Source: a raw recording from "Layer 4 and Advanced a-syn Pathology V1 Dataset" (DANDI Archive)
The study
Alpha-synuclein preformed fibrils, which seed Lewy-like aggregates, were injected into mouse primary visual cortex (V1), and neuronal calcium was imaged there in live mice: layer 4 at 3-6 months after injection, and another line at a more advanced stage.

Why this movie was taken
It is one of many recordings collected to follow activity, here a spontaneous run at 5 months in Scnn1a-Cre:GCaMP8s mouse 1305. The file does not say whether this mouse got fibrils or was a control. Two-photon imaging of GCaMP8s, targeted mainly to layer 4 excitatory neurons; it brightens when they fire and does not label aggregates. Left: fluorescence, fixed contrast. Right: same field as dF/F above each pixel's 30th percentile in this clip, black 0% to white +97%; drops below baseline are not shown, fine speckle is noise, embossed edges are motion. Raw rate 10 Hz; four frames averaged, so 0.4 s per frame and brief events are blurred. The clip is 59.6 s (raw frames 499-1098 of 3000), rigidly aligned and smoothed; bleaching is not corrected. Scale not recorded; orientation may be rotated or mirrored. No stimulus times are given.

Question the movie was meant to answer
Which cells change in brightness during this minute, when, and how are the changes arranged across the field?

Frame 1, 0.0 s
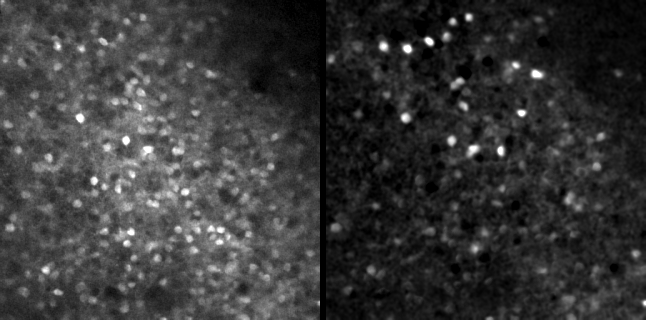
In mouse V1, layer 4 excitatory neurons receive thalamic visual input and drive one another through local recurrent synapses, while inhibitory cells, mostly unlabelled here, normally keep their firing sparse. Spikes open voltage-gated calcium channels, and the calcium that enters brightens GCaMP8s. Densely packed small somata sit in a hazy neuropil of labelled dendrites and axons. The darker corner has few labelled cells, perhaps because of a vessel overhead or weaker expression.

The recording probes which neurons fire without a stated stimulus, and whether they fire alone or together. In the wider study, seeded alpha-synuclein might shift that balance by altering synapses or excitability, but this mouse's treatment is unknown and aggregates are invisible here.

At the start the network is sparsely active: roughly fifteen to twenty somata stand clearly above their own baseline, concentrated in the upper half, including a loose row near the upper edge, while most others are near baseline. Several cells that are bright in raw fluorescence, such as the cluster in the lower middle, show little dF/F, so their brightness probably reflects indicator level or resting calcium rather than a current event. One frame cannot tell whether the active cells fired together or carry calcium decaying from earlier, separate spikes.

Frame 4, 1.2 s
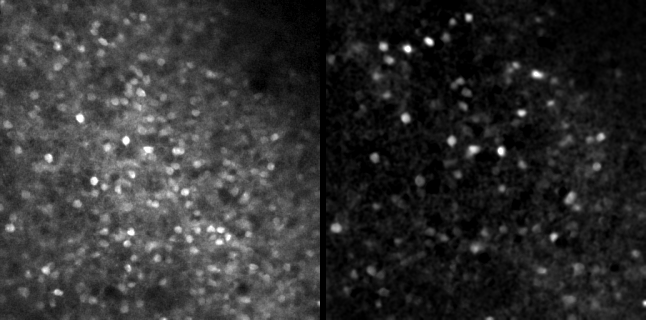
Layer 4 activity turns over cell by cell during this interval, without a shared burst. A soma at lower right switches on by 0.4 s. By 0.8 s a cell beside the upper-left row, one at mid-left and one near the left edge have brightened, and the last two still stand out at 1.2 s. These staggered, scattered onsets suggest that separate neurons reached threshold on their own mix of thalamic and recurrent input.

Much of the original group stays bright, including several cells of the upper row and the central pair, while the small cluster below that row and one upper-right cell fade. GCaMP8s signals from brief firing usually decay within about a second, so the persistent cells are probably still spiking or clearing a large calcium load; display clipping could hide some decline. The neuropil haze also dims by 1.2 s while quiet cells keep their contrast, so summed activity in dendrites and axons probably fell; a focus shift is unlikely.

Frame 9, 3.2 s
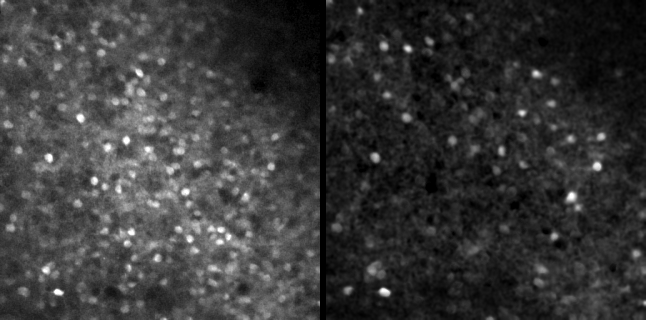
Activity passes from the early group to a few new neurons, again without a population burst. The upper-row and central cells fade stepwise over about two seconds. The left-edge cell that had recently switched on loses about a third of its signal by 2.0 s and then holds a lower level. The slower fade in the row and centre suits firing that tapers off better than one brief burst clearing, though a large calcium load could also do this.

Meanwhile a lower-left neuron brightens abruptly at 2.8 s and is stronger still at 3.2 s, probably a short spike burst. A right-side neuron, weakly active until then, jumps at 3.2 s, while a lower-right cell stays bright throughout, suggesting continued firing. A soma beside the small cluster below the upper row also strengthens in raw fluorescence from 2.0 s, though its high baseline hides this in dF/F. These cells lie far apart, so nothing points to a spreading wave.

The neuropil is quiet around 2.0–2.4 s, then rises across the field by 2.8–3.2 s without any blurring of quiet cells. This may be weak shared input or arousal reaching many axons and dendrites while few somata fire strongly.

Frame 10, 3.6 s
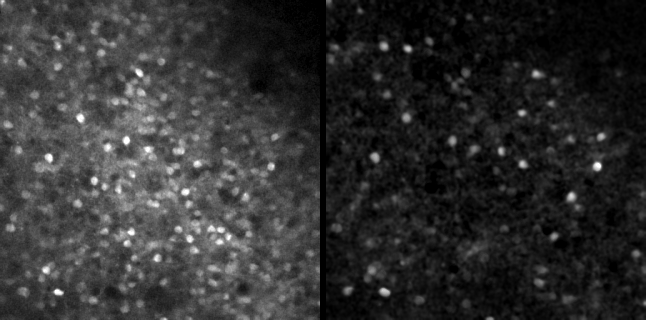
One more layer 4 neuron fires while the diffuse rise around it subsides. A soma just right of centre, only faintly above baseline at 3.2 s, is clearly bright by 3.6 s in both raw fluorescence and dF/F. Because it brightens as its surroundings dim, a general rise in neuropil or a focus change is an unlikely explanation. It probably fired a few spikes within these 0.4 s, while most nearby somata held steady or faded.

The strong lower-right neuron and the smaller soma beside it dim together, as does the lower-left neuron slightly, consistent with calcium being cleared as firing slackens. The neuron near the right edge gains a little more, so it is probably still spiking.

The neuropil rise noted at 3.2 s did not last. Quiet cells keep the same contrast as it comes and goes, which fits a short pulse of weak shared input better than a transient focus shift, though the source of that input, arousal included, cannot be told from the movie.

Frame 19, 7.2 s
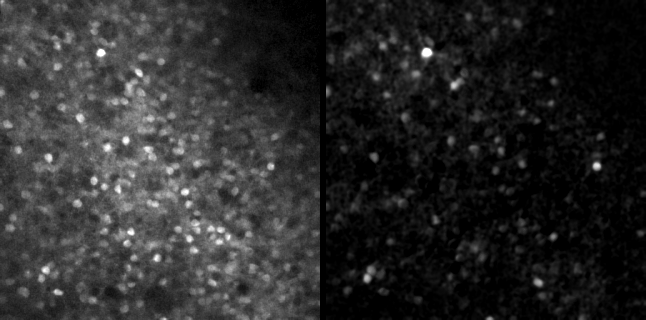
One layer 4 neuron beside the upper row begins sustained firing while most cells active at 3.6 s wind down. It is faint at 4.0 s, clearly bright by 4.8 s, stays high and is strongest at 7.2 s, in raw fluorescence too. A single brief burst would already be clearing, so it has probably kept spiking, with a further burst late on. The adjacent row cells fade meanwhile, so neighbours are not simply recruited together.

In the small cluster below the row, one soma re-brightens by 4.8 s and stays up. A lower-left soma rises by about 6 s as the nearby neuron that burst at 2.8 s declines. The strong lower-right neuron fades steadily over two to three seconds, consistent with slackening firing. The right-edge neuron dips, then recovers by 7.2 s, suggesting renewed spikes rather than slow clearance.

Tissue motion around 5.6 s embosses the whole field, so the texture then is not a population event.

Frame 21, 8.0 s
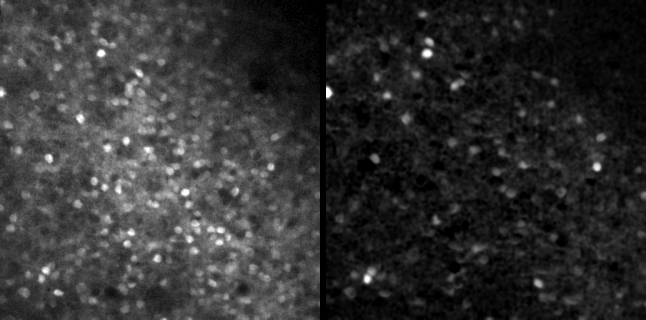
Three layer 4 neurons step up their firing, far enough apart that local spread is unlikely. A neuron at the left edge, modestly active at 7.2 s, is much brighter by 7.6 s and stronger still at 8.0 s, in raw fluorescence too. This two-step climb suggests continued spiking rather than one isolated spike. Part of its gain could come from tissue sliding into view, but the rise begins before the obvious motion at 8.0 s. The lower cell of the lower-left pair climbs over the same two frames, by about half.

The third neuron lies directly above the sustained cell beside the upper row and brightens by 7.6 s while that cell stays high. The two may share input or a synapse, but one pairing cannot show it. The right-side neuron holds its signal, so it is probably still firing.

At 8.0 s the haze lifts across the field and dark rims flank many somata. The rims look like motion, so faint new cells, such as one right of centre, are not secure evidence of firing.

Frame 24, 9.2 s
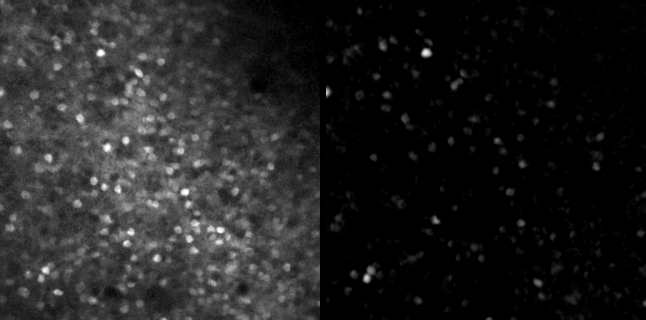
Several of the strongly active layer 4 neurons now wind down, and no population burst replaces them. The right-side neuron fades step by step from 8.0 to 9.2 s, and the left-edge neuron is clearly weaker by 9.2 s, as expected when firing slackens and calcium is cleared. The cell directly above the sustained upper-row neuron loses about a quarter of its signal by 8.4 s and most of it by 9.2 s, while that neuron stays bright. Their overlap was therefore brief, which weakens the case for strong coupling. The lower-left pair also remains high, probably with continued spiking, although its lower cell has passed its peak.

A soma in the lower field, left of centre, jumps at 8.4 s and is fading by 9.2 s, suggesting a short burst.

The neuropil haze outlasts the obvious motion, thins by 8.8 s, then drops by about a tenth across the whole field at 9.2 s. Quiet cells keep their contrast through that drop, so less summed activity in axons and dendrites is likelier than a focus shift. The somata that now look isolated are not necessarily newly active.

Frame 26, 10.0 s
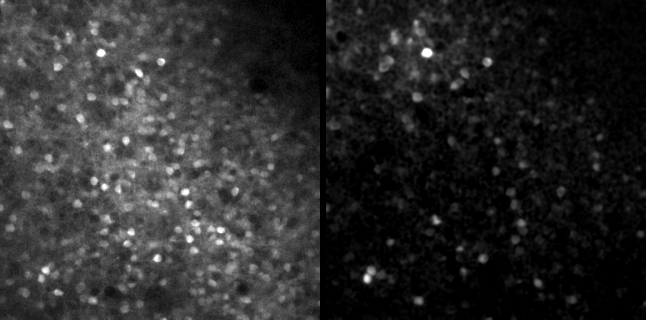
Several layer 4 neurons near the sustained upper-row cell become active almost together, the most clustered recruitment so far in these notes. Between 9.6 and 10.0 s, a soma to its right, one below it, an adjoining pair to its left and a few cells along and above the row brighten in both raw fluorescence and dF/F, while the sustained cell intensifies. Shared thalamic drive or local recurrent excitation could produce this, but 0.4 s frames cannot reveal who fired first. The left pair's rim-like signal fits calcium reported by GCaMP in the cytoplasm around a darker nucleus.

Neuropil is already recovering everywhere at 9.6 s, and by 10.0 s it rises most around these cells, to about 8% above its usual level there while the opposite lower corner stays slightly below its own. That local excess fits input or firing in nearby axons and dendrites, and a focus change is unlikely because quiet cells stay sharp.

Recruitment is not strictly local: a few lower and right-side cells also brighten. The lower-left pair stays active, whereas the left-edge neuron, still visible at 9.6 s, is nearly at baseline by 10.0 s.

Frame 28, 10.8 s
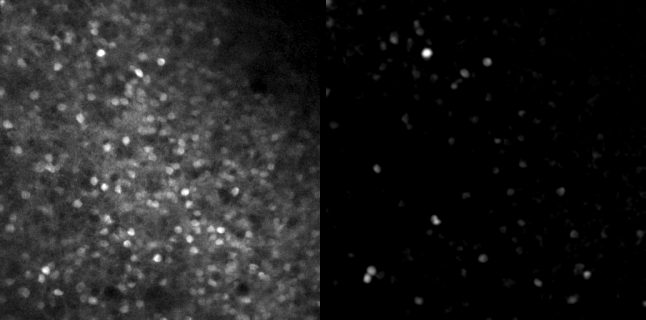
The clustered recruitment around the sustained upper-row neuron collapses within 0.8 s, so it was a short episode rather than the start of a spreading burst. The soma below that neuron and the adjoining left pair have already faded markedly by 10.4 s and are near baseline by 10.8 s, which suggests only a few spikes each. The soma to its right holds until 10.4 s and keeps about two thirds of its signal at 10.8 s, while the sustained neuron itself stays very bright, probably still firing. Its activity alone is evidently not enough to keep its neighbours active.

Elsewhere, a mid-left neuron switches on abruptly by 10.4 s and is slightly dimmer at 10.8 s, as after a brief spike burst. A lower-right soma appears by 10.4 s and holds to 10.8 s, even as its surroundings darken, so it is probably firing too. Of the lower-left pair, the lower cell weakens.

The neuropil recedes first around the upper cluster, as expected if shared local input ended. By 10.8 s it has dropped by about a tenth across the whole field. Quiet somata keep their contrast, so the drop is probably a shared lull in axons and dendrites rather than a focus change or a dimmer image.

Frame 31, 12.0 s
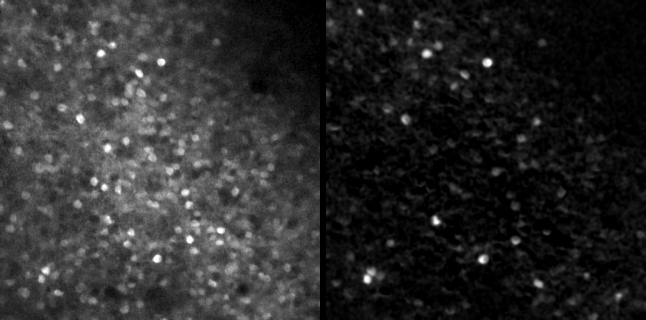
Layer 4 firing builds again in scattered cells rather than through renewed recruitment of the whole upper cluster. The soma to the right of the sustained upper-row neuron, still partly active at 10.8 s, jumps to near the top of the display by 12.0 s, while the sustained neuron dims slightly. The rise implies new spikes, and the opposite trends suggest that the two cells' firing is not tightly locked. A mid-left soma climbs stepwise from 11.2 s, as expected if it keeps spiking, whereas the mid-left neuron that switched on at 10.4 s fades to near baseline, consistent with calcium clearance after a brief burst.

In the lower field, one neuron brightens at 11.6 s and another, nearer the middle, mainly at 12.0 s. The lower-left pair diverges: the lower cell rebounds sharply while its partner holds steady, so even adjacent neurons fire separately. The lower-right soma active at 10.8 s declines slightly.

The neuropil recovers across the whole field by 11.6–12.0 s, probably as shared input to axons and dendrites returns. The tissue looks embossed at 12.0 s, so motion could account for the faint new somata then.

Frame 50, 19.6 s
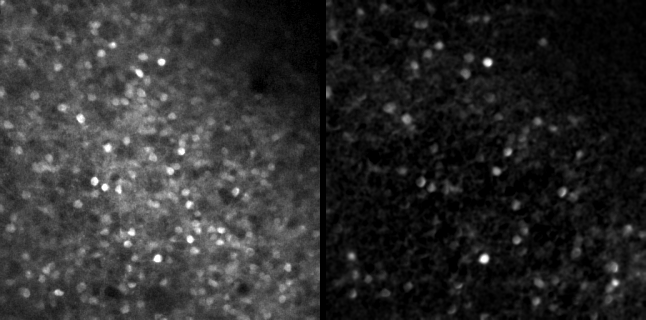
Layer 4 firing becomes dominated by two distant, persistent neurons while other cells take brief turns. The cell to the right of the formerly sustained upper-row neuron stays near the top of the display throughout. The lower-field neuron near the middle is also active throughout but fluctuates: it sags around 15 s, recovers abruptly at 15.6 s, dips again near 18.5 s and rebounds at 19.2 s. A single short burst should have cleared over these 7.6 s, and the rebounds imply fresh spikes, so both are probably spiking repeatedly. The old sustained neuron fades, its neighbour's persistence notwithstanding, which further weakens the case for tight coupling. The lower-left pair also winds down.

A mid-left neuron flares from 16.8 to 17.2 s, is much weaker by 18.4 s and is near baseline by 19.6 s, consistent with a short burst and calcium clearance. A central soma peaks around 16.0 s, falls back, and rises partly again by 19.2 s.

The neuropil, below the display floor at 13.2 s, rises in every part of the field at 16.0 s and again at 17.6 s, subsiding in between, without loss of cell contrast. Pulses of shared input would explain this. By 19.6 s several lower-right somata and the haze around them brighten together, perhaps through local or common drive, and a left-of-centre pair also rises.

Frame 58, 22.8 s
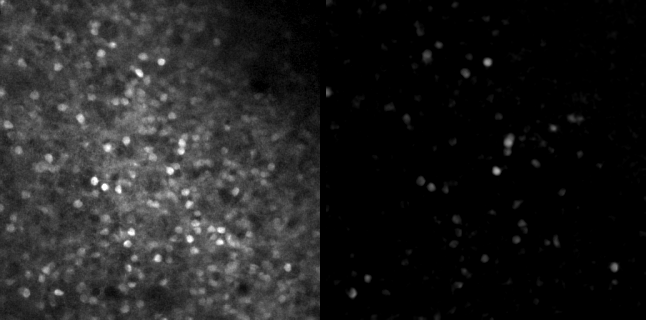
Layer 4 activity shifts from the two long-firing neurons to a loose set of cells across the middle of the field. The lower-field neuron dims strongly by 20.4–20.8 s and keeps fading to a faint level at 22.8 s, with no sign of a further burst. The upper neuron holds until about 21.2 s, then declines, so the two end their sustained firing at different times.

Right of centre, one soma brightens from 20.0 s and stays up, while a nearby central cell dips, then climbs from 20.8 s to a peak near 22.0 s. A third soma to their right appears by 20.8 s and is fading by 22.0 s, as after a short burst. One of the left-of-centre pair peaks near 21.2–21.6 s. This overlap suggests partly shared input, but the differing durations argue against a single synchronous burst.

At lower right, one soma persists as its smaller neighbour fades. The neuropil thins first on the right by 22.4 s and falls by about a tenth nearly everywhere at 22.8 s. Quiet cells keep their contrast, so lower activity in axons and dendrites is more likely than a focus or brightness change.

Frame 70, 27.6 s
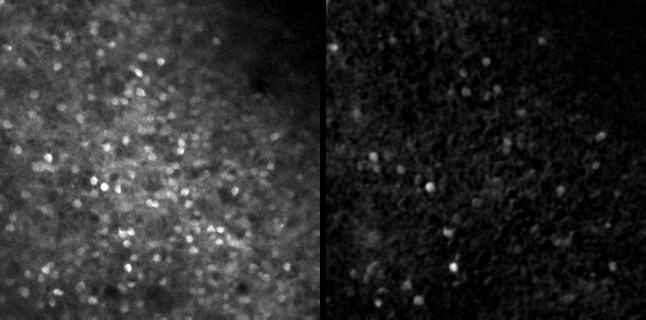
Layer 4 firing shifts from the loose mid-field set into scattered left-side and lower neurons, again with staggered onsets rather than a shared burst. The interval opens with a deeper lull: at 23.2 s neuropil brightness is about 16% below its usual level across the field, then recovers by 23.6 s, while quiet cells keep most of their contrast. A shared drop in input to axons and dendrites is the likely reason.

The right member of the left-of-centre pair strengthens by 24.0 s, falls to about half by 24.8 s, then climbs again by 25.6 s and stays high to 27.6 s. This suggests two bouts of spiking, the second sustained, while its partner stays weak, so adjacency alone does not bring joint firing.

A lower neuron is moderately active from 24.0 s, sags by 25.6 s and becomes strong from 26.4 s, when a mid-left soma is also rising. Near the lower edge, another cell peaks around 25 s and decays over the next two seconds, as after a burst. A right-side neuron flares briefly at 25.2–25.6 s, and the lower-right soma dips, recovers then, and fades, implying fresh spikes.

The central cell that was still bright at 22.8 s fades out by 26.4 s, and its right-of-centre neighbours weaken. Background texture looks embossed, especially at 26.8 s, so faint somata then are uncertain.

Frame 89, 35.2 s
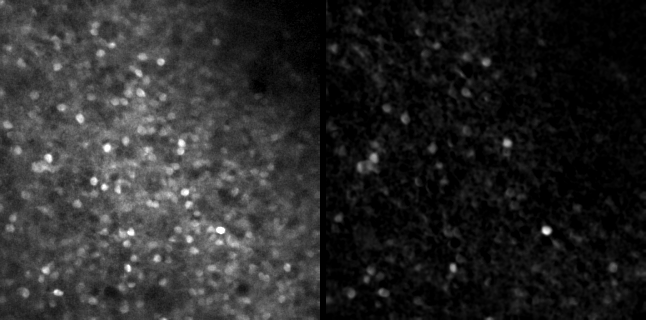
Layer 4 activity regroups around a mid-left cluster while one lower-right neuron fires in two long bouts. A mid-left soma strengthens by 30.0 s and peaks at 31.2 s, when two adjoining cells emerge. One of these peaks again near 32.4 s and then declines slowly. The other is down to about a third by 33.6 s and partly recovers later. The overlap at 31.2 s suggests shared input or local excitation, but the cells then part company, and soma-to-soma spread is unproven.

A soma farther up on the left peaks at 30.8 s, weakens, then partly recovers by 33.6–34.0 s, implying fresh spikes. The upper neuron jumps by 28.8 s, holds to 31.2 s, then dims to a lingering intermediate level. The lower-right cell switches on at 28.8 s, is already very bright from 30.4 to 32.4 s, sags near 33 s, and returns close to the display ceiling at 34.0–35.2 s. The rebound implies renewed firing rather than one slow accumulation of calcium. A central cell also stays active from 30.0 s, with maxima near 30.4 and 34.0 s, while the left-of-centre neuron is near baseline by 30.4 s.

Motion embosses the tissue at 28.8 s, so faint somata then are uncertain.

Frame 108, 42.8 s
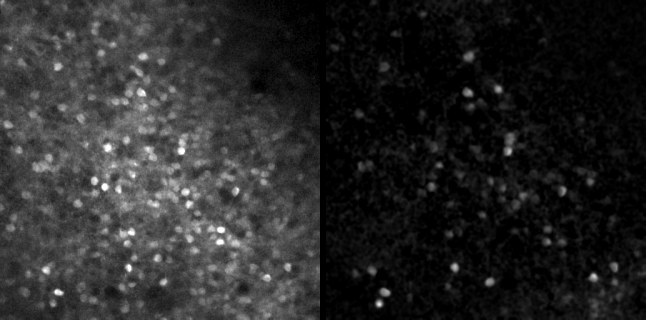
Layer 4 firing disperses from the lower-right neuron into short turns across the field, still without a population burst. That neuron has lost most of its signal by 37.6 s, as firing slackens. A left-of-centre neuron rises sharply from 35.6 s, is near the display ceiling at 36.8–37.6 s, falls abruptly by 38.4 s and is weak by 39.2 s, consistent with about two seconds of strong firing. The upper neuron also flares at 36.4 s, then fades out, as does a lower-right pair near the edge. The formerly sustained upper-row neuron brightens again at 37.2 s, the cell directly above it follows by 37.6 s, and both mostly subside by 39.2 s. This repeats their earlier brief overlap and is compatible with shared input.

At lower left, one soma and its smaller neighbour brighten together at 39.2 s. The larger peaks at 40.0–41.6 s; as it dims, the smaller dips and then strengthens to 42.8 s, so adjacent cells overlap without firing in lockstep. By 42.8 s several upper and right-of-centre somata are active, following a diffuse neuropil rise that builds from 40.4 to 41.6 s and ends by 42.4 s. Shared input could explain that order. Motion embosses the tissue at 36.4 s.

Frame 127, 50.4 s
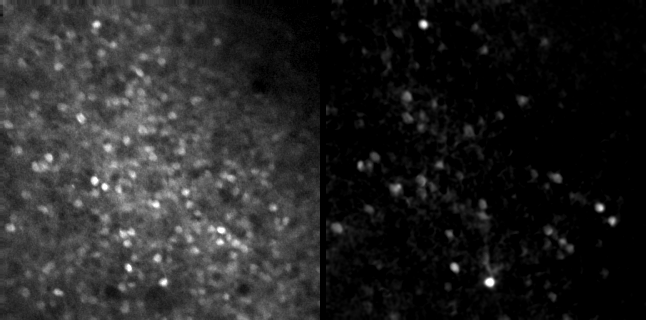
Layer 4 activity passes through a loose upper group, then reappears in widely separated neurons. The right-of-centre pair has faded by 44.0 s, while several upper somata stay active. A cell to their right joins by 44.0 s and its neighbour by 44.8 s; another peaks at 46.4–46.8 s as these two dim. The first of the two is brighter again at 48.0 s, implying fresh spikes. Shared drive could recruit this group, but each cell follows its own time course. Meanwhile one lower neuron fires strongly from 45.6 s almost to the end of the interval, probably spiking repeatedly.

A left-of-centre pair strengthens at 48.0 s, while the lower-left pair winds down. From 48.4 to 49.6 s quiet cells lose about a tenth of their contrast and the tissue is embossed, so focus was briefly lost and most faint texture then is not firing.

As sharpness returns at 50.0 s, a lower neuron brightens and two thin processes light up in a V from its soma. By 50.4 s the soma is near the display ceiling and the processes are fading, as expected if calcium rises in its dendrites during strong firing and clears sooner there. A soma near the upper edge and two at the right also stand out. Separate bursts are likely, but a residual change of depth may contribute.

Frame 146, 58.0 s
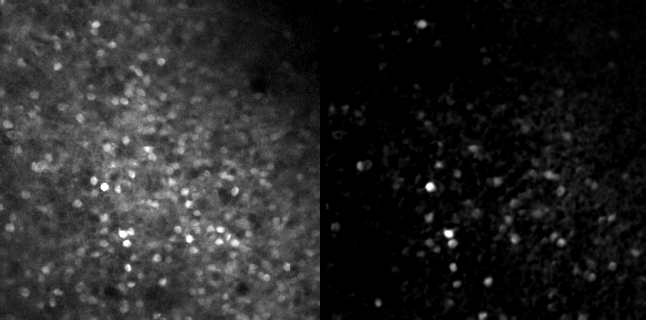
Layer 4 activity moves from the scattered 50.4 s cells to two persistent neurons left of and below centre, after a brief local recruitment. The lower neuron stays bright until about 52.4 s, then falls to an intermediate level by 53.2 s, so it may still fire weakly, while the right-side pair fades out by 54.4 s.

Between 51.6 and 52.0 s a lower-left soma, the cell beside it and one farther right brighten together. Shared input or local excitation could do this. The other two fade within about a second, as after a few spikes, but the lower-left soma stays near the display ceiling. The right member of the left-of-centre pair rises at 52.8 s and is very bright from 53.6 s. Both stay high to 58.0 s, also in raw fluorescence, so they have probably kept spiking.

Two cells below the lower-left neuron strengthen over the next few seconds, perhaps through shared drive. A lower-right soma peaks around 55.6–56.8 s and then weakens, as after a shorter burst.

The neuropil falls to about 20% below its usual level at 53.2 s, the deepest lull in the clip, and most of it recovers by 54.0 s, probably reflecting a shared drop in input. It then returns mainly on the right by 58.0 s. Regional input to axons and dendrites could explain that imbalance, but so could a tilt in focus.

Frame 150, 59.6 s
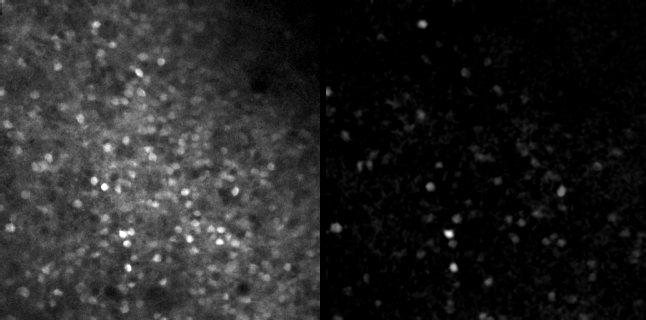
Layer 4's two persistent neurons part ways as the clip ends, so whatever drove them was not tightly shared. The left-of-centre neuron stays strong to 58.8 s, then fades markedly by 59.2–59.6 s, as expected when firing stops and calcium is cleared, while the lower-left neuron remains near the display ceiling, probably still spiking. The two cells below it also diverge: the adjacent one weakens from 58.4 s, whereas the farther one peaks at 58.8 s and stays bright, which weakens the case for a common local drive. A soma just above the lower-left neuron emerges by 59.2 s, and a right-side soma strengthens by then and holds, probably with new spikes, while several lower-right cells fade.

The neuropil haze becomes field-wide at 58.8 s and collapses within 0.4 s. Small movements emboss the tissue at 58.0 and 58.8 s, but quiet cells blur only slightly, so a brief shared rise in axons and dendrites remains as likely as a focus change.

Across the minute, about a tenth of the detected somata are active at once, mostly in staggered turns by scattered cells with occasional loose local groups, which alone says nothing about pathology.

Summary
In V1, layer 4 excitatory neurons combine thalamic and recurrent input; in other mouse work, intracortical excitation amplifies the thalamic drive (PMC5199194). Inhibition normally keeps their firing sparse, and calcium entering with spikes brightens GCaMP8s. Here a small, changing set of neurons, about 9% of the detected somata, was active at any moment, and a typical episode lasted about 1.2 s. The opening was the busiest time: 21–29 somata were active in the first 3.2 s, and an upper group faded over two to four seconds. One neuron beside the upper row then fired persistently from 4.8 s. Several neighbours joined it around 10.0 s, but that episode collapsed by 10.8 s. Two distant neurons dominated 12.0–19.6 s, followed by mid-field cells near 21–22 s. A mid-left cluster peaked at 31–33 s, and a lower-right neuron fired strongly at 30–32 and again at 34–36 s. After short, scattered turns, a lower-left neuron switched on with two others at 52.0 s and stayed bright to the end, while a left-of-centre neuron was bright from 53.6 s and faded by 59.6 s. Brief signals suggest short bursts, and long ones probably repeated spiking. Neuropil rose and fell across the whole field, with lulls at 9.2, 10.8, 23.2 and 53.2 s that mostly spared the contrast of quiet cells, as expected if shared input to axons and dendrites lapsed. In layer 2/3 of mouse V1, neuropil is likewise coherent over at least 200 μm (PMC5519560).

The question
The movie answers this partly. It shows clearly which strong cells changed and when, within 0.4 s. Examples are the upper-row cells (0.0 s), the sustained cell beside that row (7.2 s), the neuron to its right and a lower-field neuron (12.0 s), the lower-right neuron (30.4 and 34.0 s) and the lower-left neuron (52.0 s onward). Changes were mostly scattered and staggered, with loose local groups at 0.0, 10.0, 31–33 and 52.0 s. Nearby cells were only slightly more correlated than distant ones. No field-wide somatic burst or travelling wave was evident. Weak cells remain uncertain, especially near 5.6, 8.0, 28.8, 36.4 and 58.0–58.8 s, and at 48.4–49.6 s when focus was briefly lost. Firing order within 0.4 s and the cause of the activity cannot be determined. Nor can any effect of fibrils, which in layer 2/3 of somatosensory cortex raised spontaneous activity and synchrony (PMC8643497).

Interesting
1. Several somata lie at or below their own baseline at 0.0 s, appearing as round dark spots because the surrounding haze is raised. Some match later active neurons: the upper strong cell of 12.0 s was below baseline, the lower one at it. One cell below the upper row roughly doubles relative to its surroundings by about 3.2 s, yet dF/F hides much of this because its baseline is high. The network may have passed from one active set to another. I am fairly sure of the match and less sure of the cause; quiet cells keep their contrast, which makes a focus change less likely. Compare each frame with a z-stack and use the full recording for baselines.

2. Some neurons stay bright for many seconds, such as the upper neuron at 12.0–19.6 s. Repeated spiking from sustained input or higher excitability is likely; slow calcium clearance is possible. Targeted electrical recording during imaging would separate these.

3. Adjacent neurons often diverge, as in the lower-left pair, where one cell rebounded by 12.0 s while its partner held steady. They may receive different input or inhibition. I am confident of the divergence but not of its cause. Correlate pairs by distance over the full recording after neuropil correction, then test connections with paired recordings.

